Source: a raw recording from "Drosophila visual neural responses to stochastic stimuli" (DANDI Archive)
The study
The authors image neurons of the motion-detection circuit in the optic lobe of living fruit flies during visual stimulation, and alter ion channel expression in single cell types to ask how input timing relates to the speed tuning of motion detection. T4 (light edges) and T5 (dark edges) are the direction-selective cells; Mi4 is one of the inhibitory inputs to T4.

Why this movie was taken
It is one of many recordings, collected to compare manipulated flies with controls. By its label this is a genetic control, a female with the Mi4 driver and no manipulation. T4 and T5 express GCaMP6f, brighter when calcium rises; two-photon excitation at 930 nm. Left: fluorescence, fixed contrast. Right: dF/F against each pixel's 25th percentile in the clip, black -36.5%, white +385%. The clip covers 0 to 59.69 s in 195 frames, each averaging 4 raw frames (about 0.31 s at the stated 13 Hz; the series header says 3 Hz), so faster events are blurred. Only the first 780 of 12762 raw frames are shown. Stimulus content and times are not stored; stripes or uniform flicker are probably stray stimulus light. Frames appear already motion-corrected; black margins and jumps can remain. Bleaching is uncorrected. Scale is not recorded; the view may be rotated or mirrored.

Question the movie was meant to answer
In a control fly, does calcium in T4 and T5 change during the session and, if so, where and when?

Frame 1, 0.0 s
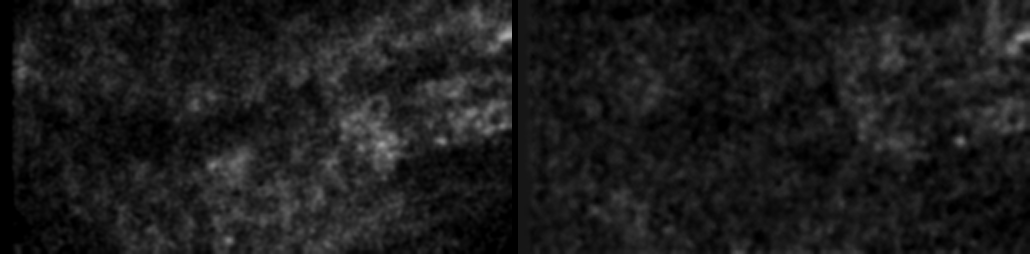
T4 and T5 neurons are where the fly's eye first computes motion direction: T4 dendrites in the medulla compare light-edge signals from neighbouring points, and T5 dendrites in the lobula do the same for dark edges. Each cell combines faster and slower inputs, excitatory and, for T4, inhibitory ones such as Mi4, so that it depolarises most to one direction; calcium then enters and GCaMP6f brightens. From other work, their axons sort by preferred direction into four lobula plate layers. The study changes ion channels in single cell types to shift input timing; this Mi4-driver control should show the unmanipulated circuit.

At the start, the labelled neuropil is mostly quiet. GCaMP6f marks oblique bands split by a darker gap, probably layers of T4/T5 terminals, although one plane with no second marker cannot separate T4 from T5 or name the layers. Most of the tissue, including the close-up region, sits near its own baseline in dF/F. The band ends at one side and a patch beside them are modestly raised, with a few small brighter spots, so some terminals may already hold extra calcium. A single noisy frame cannot tell whether that is a visual response, spontaneous activity or fluorescence not yet bleached.

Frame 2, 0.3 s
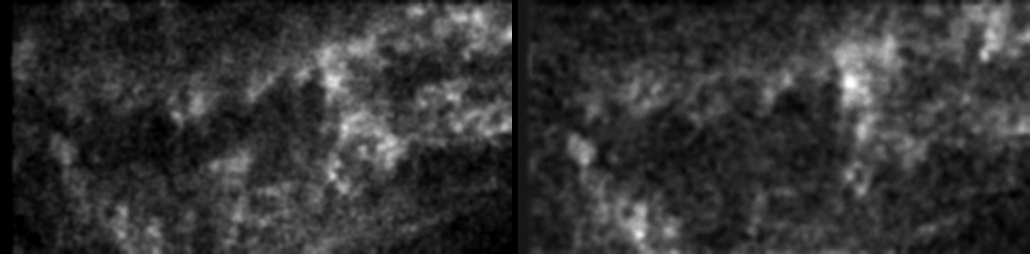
Calcium rises quickly in several separate groups of T4/T5 processes. The strongest GCaMP6f increase runs as a beaded chain across the inner ends of the two bands; its brightest spot goes from near baseline to a several-fold rise within one 0.3 s step. A strip on the far side of the dark gap and the outer end of the upper band brighten too, while the gap stays lower. Such a fast rise suits synaptic drive depolarising many cells together and opening voltage-gated calcium channels, probably a visual response, though no stimulus time confirms it.

The strongest rises follow tissue rather than stripes, so stray stimulus light cannot explain them. The field as a whole also lifts, from about 4 to 53% above baseline, and even the darkest tissue brightens, so stray or scattered light probably adds a diffuse part. Cells whose receptive fields and preferred direction or contrast match the input may be the ones responding. Because the active chain joins the bands, reading them simply as parallel terminal layers is now less secure.

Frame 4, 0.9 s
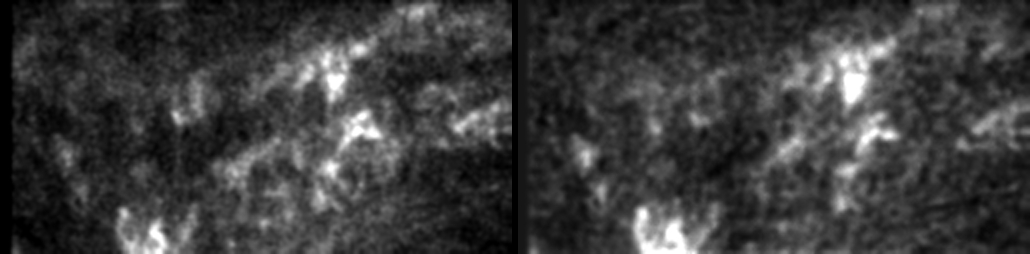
Calcium keeps building in some T4/T5 groups while falling in others, so the cells are not following one shared signal. The group on the far side of the dark gap rises most abruptly, going from moderate to near the top of the dF/F scale in one 0.3 s step. It then stays high as a neighbouring process joins it. Along the chain, the upper cluster climbs more gradually to a similar level and a branched process below it switches on by 0.6 s. By 0.9 s an oblique process inside the chain and the outer end of the lower band have also risen, while the outer end of the upper band has faded.

Sustained rises suggest continuing synaptic drive, with calcium entering faster than it is cleared, though GCaMP6f's own decay also prolongs them. The staggered timing would fit a changing visual scene reaching different receptive fields or direction-tuned subtypes in turn, but this is a guess without stimulus times. Opposite changes argue against bleaching or uniform stray light; slight tissue movement through focus could still reshape the smaller beads.

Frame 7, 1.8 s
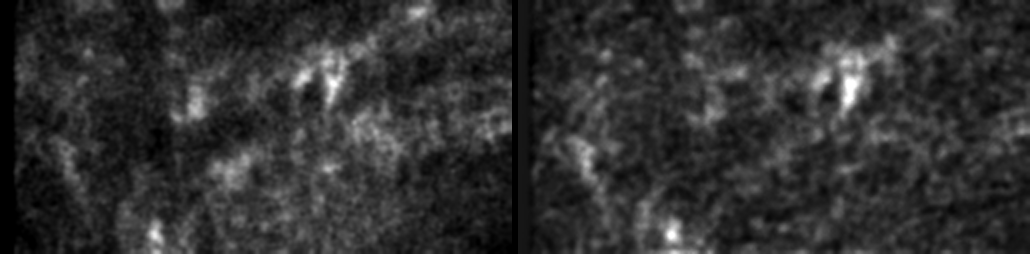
Most T4/T5 groups are now recovering: their drive has probably weakened, and pumps and exchangers are clearing calcium faster than it enters. The branched process below the upper cluster falls first, from strongly raised to near baseline by 1.5 s. The group beyond the dark gap shrinks over the same period to a small active core, although the oblique strand beside it brightens again at 1.8 s. The outer end of the lower band holds its calcium until about 1.2 s before fading. Falls this quick are close to what GCaMP6f's own decay allows, suggesting that input there ended fairly abruptly.

The wedge-shaped process in the upper cluster is the exception, staying near the top of the dF/F scale while its edges narrow, so it probably still receives drive; display clipping may hide an early decline. The process just beside it is rising again by 1.8 s. A separate cluster lying beyond the inner ends of both bands rises around 1.5 s and eases at 1.8 s, perhaps a later, smaller response. Different offsets, like the staggered onsets, suggest locally timed inputs.

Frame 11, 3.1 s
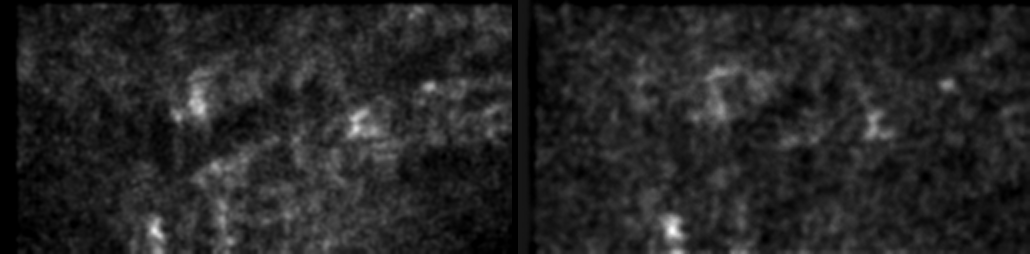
The recovery was only a lull: T4/T5 processes enter a second wave of calcium entry, briefer and smaller in area than the first, then clear most of it within a second. By 2.2 s the wedge is still strongly raised, and the process beside it, a strand running down to the lower band, separate branched processes within that band and the cluster beyond the bands' inner ends brighten together. The wedge falls by 2.5 s, while activity persists along the lower band's inner edge and a new process lights between it and the cluster. By 3.1 s the chain is near baseline, but the cluster keeps a moderate rise, so its input probably lasts longer.

The wedge's quick collapse makes slow clearance a poor explanation for its earlier plateau; continuing synaptic drive fits better. The shifting set of active processes suggests inputs reaching different receptive fields or subtypes in turn, still a guess without stimulus times. A different branched process in the lower band is now weakly active. The spot at the lower margin dims and returns, which could be renewed input, though tissue movement at that edge makes this uncertain.

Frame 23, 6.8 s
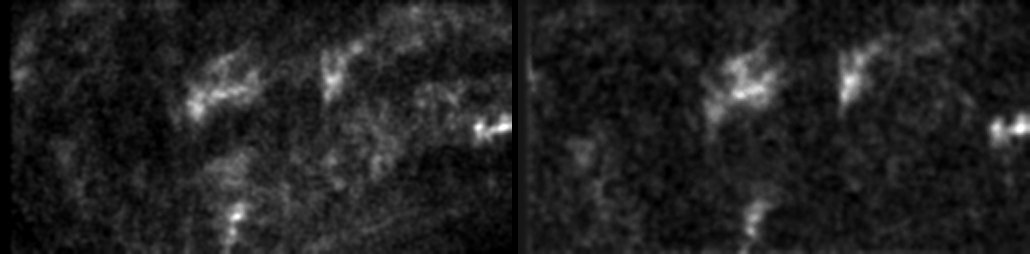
T4/T5 activity falls to a low between about 3.7 and 5.5 s, then returns as a third wave. During the lull the inner end of the upper band keeps a modest calcium rise for nearly 2 s, while a beaded strip along the lower band's edge flares at 4.0 to 4.3 s and clears by 4.9 s. A branched cluster beyond the bands' inner ends then rises from near baseline at 5.5 s, first by 6.2 s, dips at 6.5 s and is strongly raised by 6.8 s. The upper band's inner end, after dimming at 6.2 s, rises sharply at 6.5 s, and by 6.8 s the lower band's outer end and a process at the lower margin have joined.

That process lies apart from the spot active at 3.1 s, so a different neurite is probably active. Near-synchronous rises at separate sites, with quiet neuropil between, suggest input shared by selected cells, perhaps a visual change matching their tuning, and argue against uniform stray light. The cluster's earlier start fits locally timed input. Without stimulus times, spontaneous activity remains possible.

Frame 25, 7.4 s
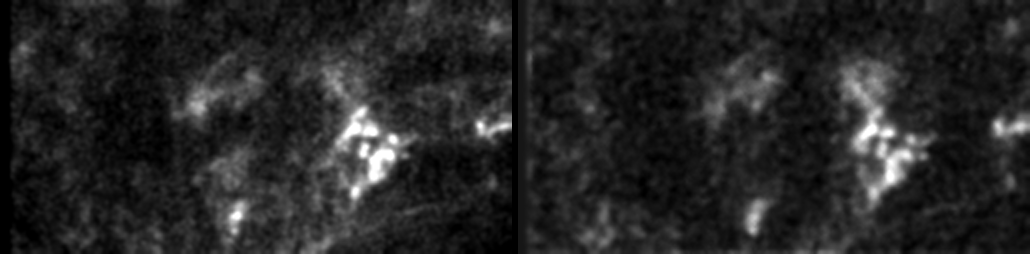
Calcium activity now passes to a new group of T4/T5 processes while others decline. At the inner end of the lower band, a branched arbor is near baseline at 6.8 s. One strand brightens by 7.1 s with a faint outline of the rest, and by 7.4 s beads throughout the arbor approach the top of the dF/F scale. The beads are probably swellings along the terminals of one or a few cells, where calcium entry would drive transmitter release. Part of the 0.3 s stagger could be recruitment of neighbouring cells.

Meanwhile the cluster beyond the bands fades steadily, and the lower band's outer end peaks at 7.1 s before easing. The upper band's inner end becomes dimmer and broader, joining the new arbor, so nearby processes may have replaced those first active. The lower-margin process stays active and in place, arguing against a whole-plane focus shift. A feature crossing successive receptive fields could produce this handover, but stimulus times are missing.

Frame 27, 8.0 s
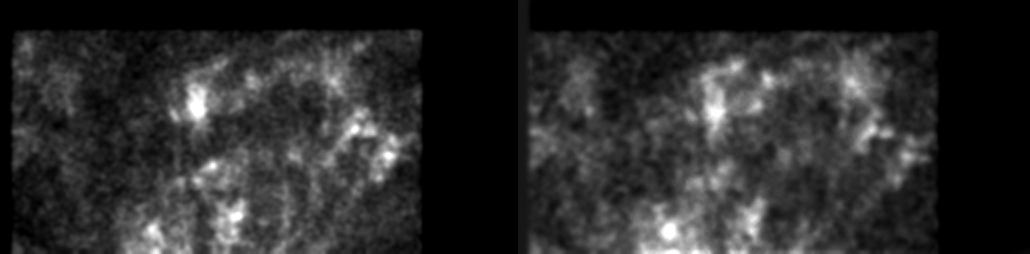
T4/T5 calcium moves on again: the inner-end arbor begins to recover while a new group near the lower margin, on the side away from the bands, switches on. That group goes from faint to near the top of the dF/F scale between 7.4 and 7.7 s, as the lower band's outer end collapses and the arbor's lower beads dim. Calcium entry in one set of processes alongside clearance in others again fits locally timed drive, visual or spontaneous.

The 8.0 s rise is less secure. The cluster beyond the bands' inner ends brightens sharply, the lower-margin process recovers, and faint spots appear between them. The new margins show a large motion correction just then, so the brain probably moved, perhaps as the fly moved, and this may have brought other neurites into focus. A diffuse glow also rises from 7.4 to 8.0 s even in the darkest tissue, and other control recordings brighten at about this time, so part of the field-wide lift is probably stray stimulus light. Renewed calcium entry is possible, but only persistence once the tissue settles would support it. The bands' outer part is now out of view.

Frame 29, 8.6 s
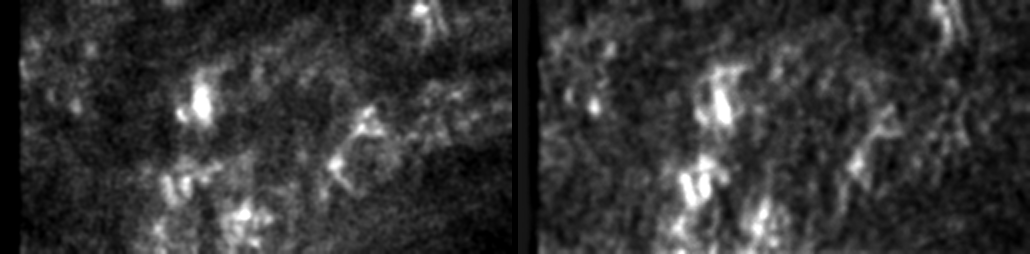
Persistent calcium now supports the 8.0 s rise as real T4/T5 activity. The cluster beyond the bands' inner ends swells to the top of the dF/F scale at 8.3 s and is still there, narrower and sharper, at 8.6 s, once the margins show that most of the displacement is over. The weaker spots arching away from it fade by 8.3 s, so they were probably neurites passing through focus.

Between this cluster and the lower margin, another group goes from weakly raised at 8.0 s to strongly active by 8.6 s, ending as two short parallel processes. They may be neighbouring neurites recruited by shared input, although residual movement could reshape or even double one process. The group just below fades while the lower-margin process stays active, again pointing to local drive. The inner-end arbor keeps only a modest rise. A strongly active process near the bands' outer part is back in view, but its onset was missed. Movement coinciding with activity could mean that behaviour modulates these cells, but this is a guess.

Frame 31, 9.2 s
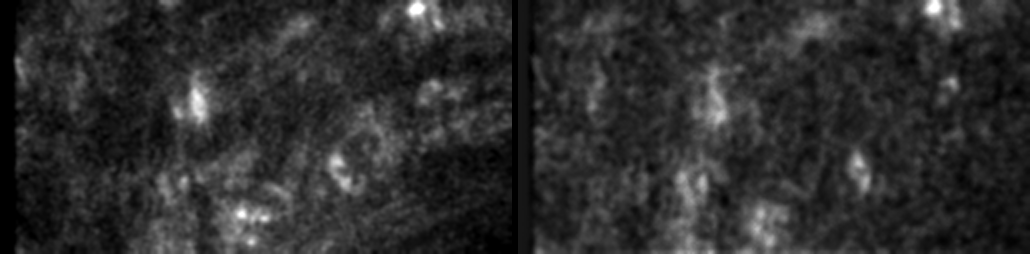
Many of the T4/T5 groups active around the movement now lose calcium together, so their drive has probably weakened and calcium is being cleared faster than it enters. The cluster beyond the bands' inner ends loses about half of its rise by 8.9 s, then holds the rest, still nearly threefold above its baseline, as if input continues. The two parallel processes fall to about half more evenly over both steps, keeping their shape and spacing while the margins shift little, so they are more likely two neurites or branches than one doubled by motion. The lower-margin process also declines, although its beads still stand out in raw fluorescence, which suggests high resting brightness there.

Recovery is not universal. In the inner-end arbor, the lower strand flares at 8.9 s as the upper branch fades, then subsides by 9.2 s, while the process near the bands' outer part strengthens further, to near the top of the dF/F scale. These exceptions favour locally timed input over a uniform focus or light change, though brain resettling may have sharpened some declines.

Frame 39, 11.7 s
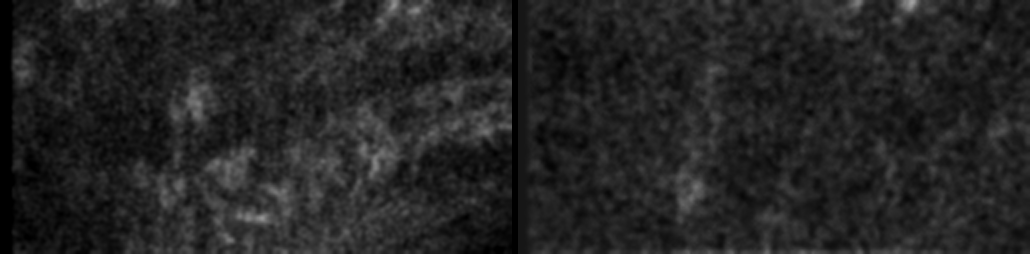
Sizeable calcium plateaus in several T4/T5 groups last until about 10.8 s and then end almost together, as if a shared drive were withdrawn. The inner-end arbor drops out first, mostly by 9.5 s, and the process near the bands' outer part falls from its peak. The cluster beyond the inner ends and the lower-margin process stay raised for longer, longer than GCaMP6f decay alone would easily explain, so input probably continued.

The paired processes strengthen again at 9.8 s, appear as a ring at 10.2 s and then, by 10.5 s, as three brighter beads. This suggests renewed calcium entry into a branched arbor or several neurites, so the earlier reading of just two was too simple. By 11.4 s the cluster and lower-margin process have nearly cleared, and the beads follow by 11.7 s. The lower band's outer end flickers, raised at 10.8 s, quiet at 11.1 s and raised again at 11.4 s, which argues against a uniform light change. Without stimulus times, visual offset and a spontaneous lull remain indistinguishable.

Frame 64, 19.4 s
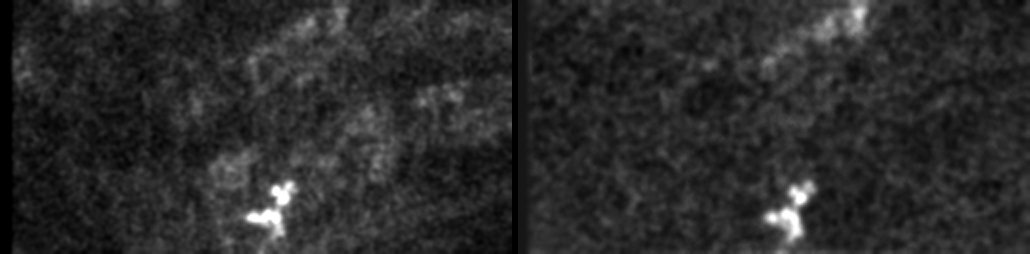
After its longest lull so far, the T4/T5 population becomes active again. The lower-margin process flares once more at 12.3 s and is much weaker by 12.6 s. No strong calcium rise then appears until about 17 s; only a faint remnant at the lower margin shows near 13.5 to 14 s, so there was probably little effective drive, although brief events could have been missed. The resting bands remain visible, so the near-silence is not loss of focus. The whole field sits about 20% above baseline, a featureless glow more like stray light than calcium.

Activity returns locally: one strand of the lower band brightens weakly around 16.9 s and is gone by 18.2 s. By 17.5 s the upper band's inner end and a process near the lower margin are both raised. The lower process dips at 18.5 s and then climbs to the top of the dF/F scale by 19.4 s as linked beads, probably swellings of one or a few neurites receiving stronger input. The upper group loses its inner part and keeps an oblique strip active from the start, so some of its neurites lost drive before others. Stable resting structure and these opposite changes favour local drive over movement or stray light; whether it is visual remains unknown.

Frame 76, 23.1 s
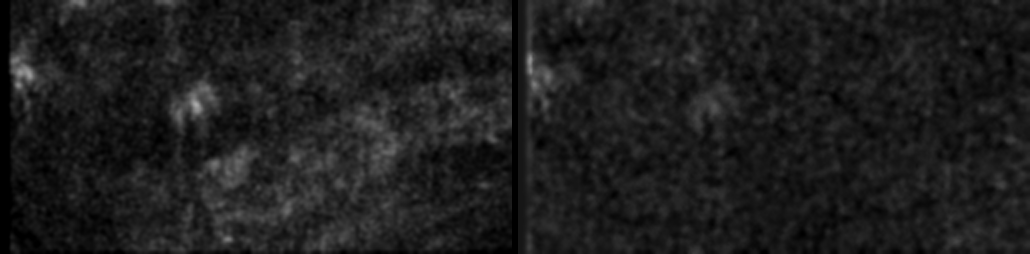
The calcium events in T4/T5 end and the population goes quiet again before different processes start to activate. The linked beads near the lower margin have lost about half of their rise by 20.0 s, leave only a diffuse remnant at 20.6 s and reach baseline by about 21.8 s. This decline, slower than some earlier falls, suggests that drive tapered off while pumps and exchangers cleared the calcium. The lower branch fades ahead of the upper beads, so they may belong to separate neurites or have received input for different lengths of time. The upper band's oblique strip is almost gone by 20.6 s.

After a brief lull, a process at the field edge beyond the bands' inner ends begins as a spot at 22.2 s and becomes a raised branched patch by 22.8 to 23.1 s. A cluster between it and the bands begins to rise modestly. Local input is likely, because the resting structure holds its position while the field-wide glow slowly dims, although edge cropping makes the outer process less secure.

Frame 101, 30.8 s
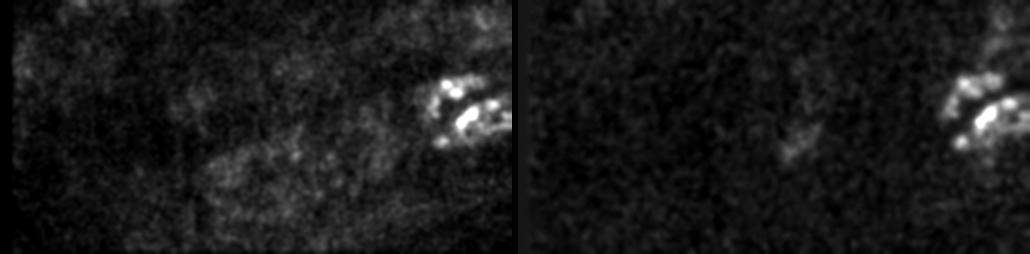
T4/T5 calcium moves through a run of weak local events, pauses, and then surges at a new site. The cluster beyond the bands' inner ends peaks at 23.4 s and wavers, as the field-edge process fades almost to baseline by 24.0 s. The field-edge process is active again from 25.2 to 26.8 s, together with the upper band's inner end, which makes one focus shift an unlikely cause. Faint, scattered activity at 27.1 s gives way to near-baseline tissue at 28.3 s. A separate oblique strand beyond the dark gap rises weakly at 28.9 s, and separate beads in the lower band flash at 29.5 s and are almost gone by 29.8 s. Meanwhile the field-wide glow dims evenly, which is more like stray stimulus light than calcium.

At 30.5 s a process at the inner side of the lower band flares, and the lower band's outer end and adjoining gap begin to light. By 30.8 s they hold two curved rows of beads near the top of the dF/F scale. They are probably terminal swellings of a few neurites receiving strong shared input; their separation could reflect neighbouring layers, but that is a guess. Such bright beads amid quiet, steady neuropil favour local calcium entry.

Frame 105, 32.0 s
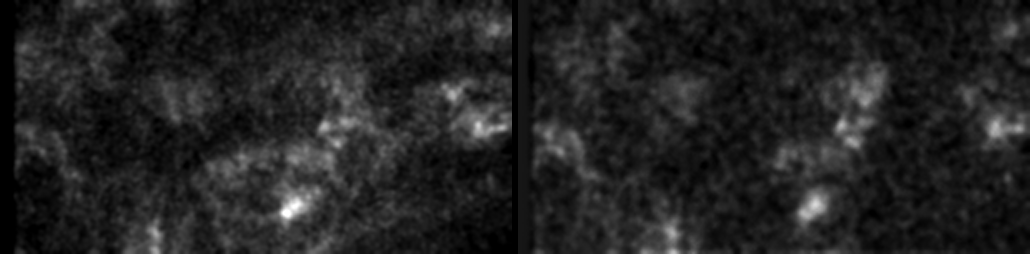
T4/T5 calcium passes from the bands' outer end to processes nearer their inner ends, then appears at scattered sites. Both bead rows dim together by 31.1 s, and the row in the gap is almost gone by 31.4 s. This paired decline supports shared input that ended quickly. A differently shaped process beside the lower row then brightens, nears the top of the dF/F scale at 31.7 s and fades by 32.0 s, probably a neighbouring neurite with its own brief drive; it lies where a process was active at 7.1 s.

Near the inner ends, a short bead chain appears at 31.1 s and spreads in both directions by 31.7 s, as if more branches or neighbouring cells were recruited; its central beads then fade before the upper part. At 32.0 s a compact process below it flares, with weaker rises at the lower margin and in the oblique strand beyond the dark gap, away from the field-edge process seen earlier. Their synchrony could reflect shared drive. Stray light is also beginning to rise, but it would lift the tissue evenly, so persistence of the separate rises matters.

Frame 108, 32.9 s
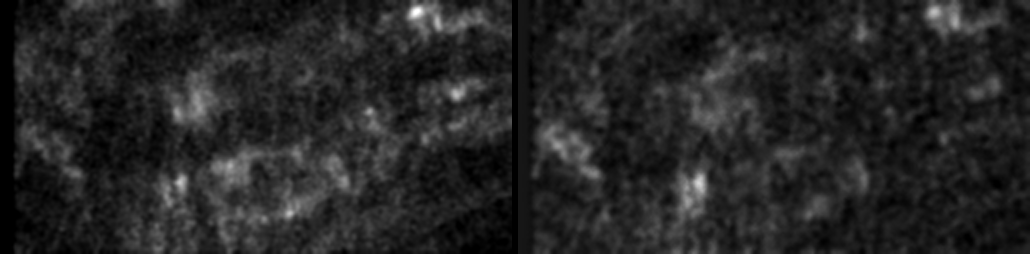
The T4/T5 processes that rose together at 32.0 s now separate, which points to locally timed inputs more than to one shared drive or focus shift. The compact process loses most of its calcium by 32.6 s, and the bead chain above it fades over the same steps. The oblique strand beyond the dark gap strengthens at 32.3 s and stays raised through 32.9 s, so its activity is probably real. The lower-margin spot peaks at 32.3 s and fades over the next two steps. Just inside it, another process grows stepwise into two strongly raised strands by 32.9 s, probably neighbouring neurites or branches recruited by continuing synaptic drive. The cluster beyond the inner ends also rises at 32.3 s and keeps a moderate, diffuse rise.

The bands' outer end switches too: its earlier bright process fades, and a separate one flares by 32.9 s. This trio of paired strands, cluster and outer process was also active near 8.6 s, so the same cells have probably been recruited again. Both times the field-wide glow had just stepped up, evenly enough to suggest stray stimulus light, so a repeated visual stimulus is a likely cause. In other work control T4/T5 hardly respond to full-field flashes [PMC13211874], so motion or pattern is a better candidate than brightness alone.

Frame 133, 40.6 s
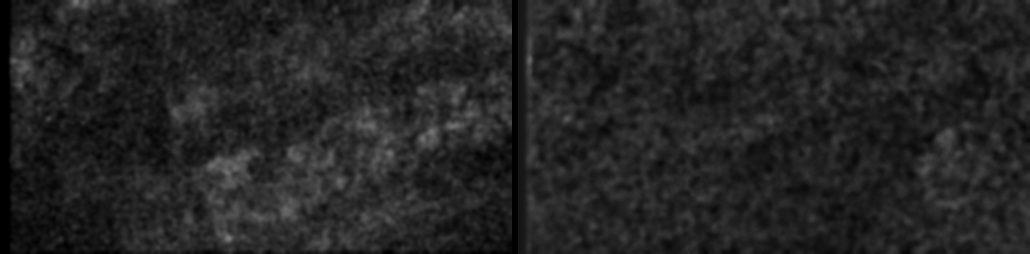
The T4/T5 population winds down its mixed activity, concentrates calcium entry in a few processes led by one beaded group, and then falls nearly silent. The strand beyond the dark gap has cleared by 34.2 s and the paired strands near the lower margin are about half as strong, while the cluster beyond the inner ends keeps a modest rise until it too fades by 35.4 s. Weak activity then lingers mainly in the upper band.

A process at the lower band's outer part, faintly raised from 34.2 s, becomes a strong bead chain by 36.9 s. At 37.2 to 37.8 s a strip along the upper band and a compact process near the lower margin are active with it, so drive reaches several groups at once. By 38.2 s the chain's outermost beads have faded while the inner ones near the top of the dF/F scale; the outer ones return briefly at 38.5 s. The inner beads hold their position, so input probably varied between neighbouring neurites or branches rather than the tissue moving.

By 39.4 s this chain has collapsed, and at 40.6 s only a faint, diffuse rise remains beside it. The resting bands persist, so withdrawn drive explains the quiet better than a loss of focus.

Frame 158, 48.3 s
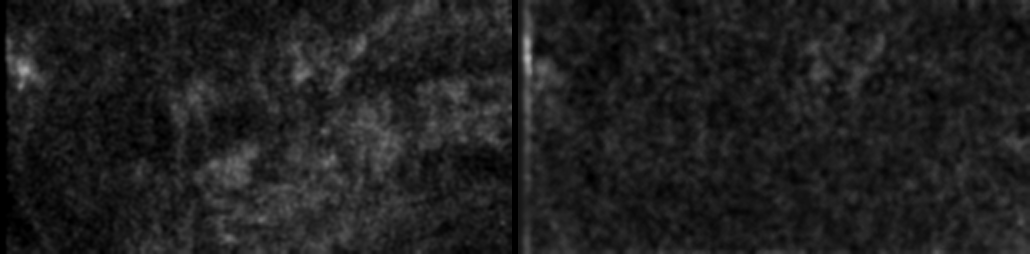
T4/T5 calcium returns after the silence, moves from one arbor to another, then clears again. By 41.8 s a ring-shaped process just beyond the lower band's inner end, another toward the lower margin and a field-edge strand are all raised. At 42.2 to 42.5 s a weaker chain links the ring, through the cluster, to the upper band's inner end. By 43.1 s only the ring remains strong, as three or four beads, probably terminal swellings with continuing synaptic drive. It lies at the site of the ring and beads seen around 10.5 s, so the same neurites may have been recruited again.

From 43.4 s the ring fades in place while the upper band's inner end, weakly active earlier, becomes strongly raised and stays so through 44.3 s. A thin process runs from it toward the lower band, clearest at 43.4 s, perhaps an axon carrying calcium between the two bands. These opposite changes favour local drive.

All but the upper band's outer part is quiet by 45.8 s. Weak rises appear at 48.3 s in the upper band and at the field edge; the tissue holds its position, so weak calcium entry is likelier than movement.

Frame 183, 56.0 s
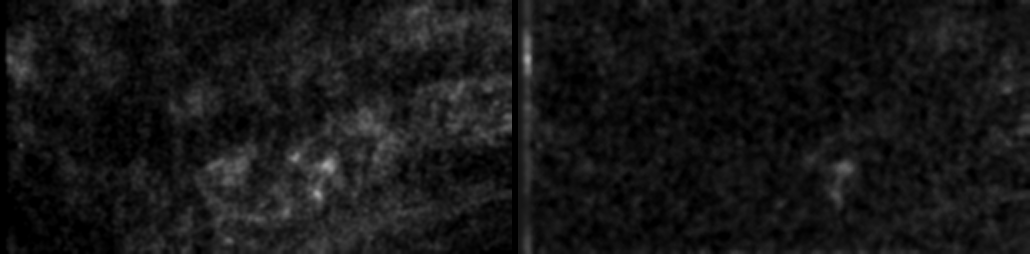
T4/T5 calcium entry passes through separate, brief local events with quiet gaps, so different small groups of cells seem to be driven in turn. The field-edge process, weakly raised at 48.3 s, peaks at 48.9 s and stays raised as a branched patch to about 50.5 s, although edge cropping remains a caution. As it fades, a Y-shaped process at the upper band's inner end, faint at 50.2 s, switches on by 50.5 s and lasts about a second, probably an arbor of one or a few neurites receiving strong synaptic drive. The same pair of sites was active around 25 to 27 s, so a repeating stimulus may be reaching the same cells.

Both are near baseline at 52.3 s. By 53.5 s the lower band holds a ring of beads and a brighter hooked process, and at 53.8 s stronger beads toward its outer end, perhaps neighbouring terminals sharing input. These clear by 54.2 s, but the outermost end of the band is active again at 54.5 s and more strongly at 55.1 to 55.4 s, before a smaller branched process nearer the inner end activates at 56.0 s. The lower band's resting structure persists through the quiet gaps, favouring withdrawn drive over focus loss.

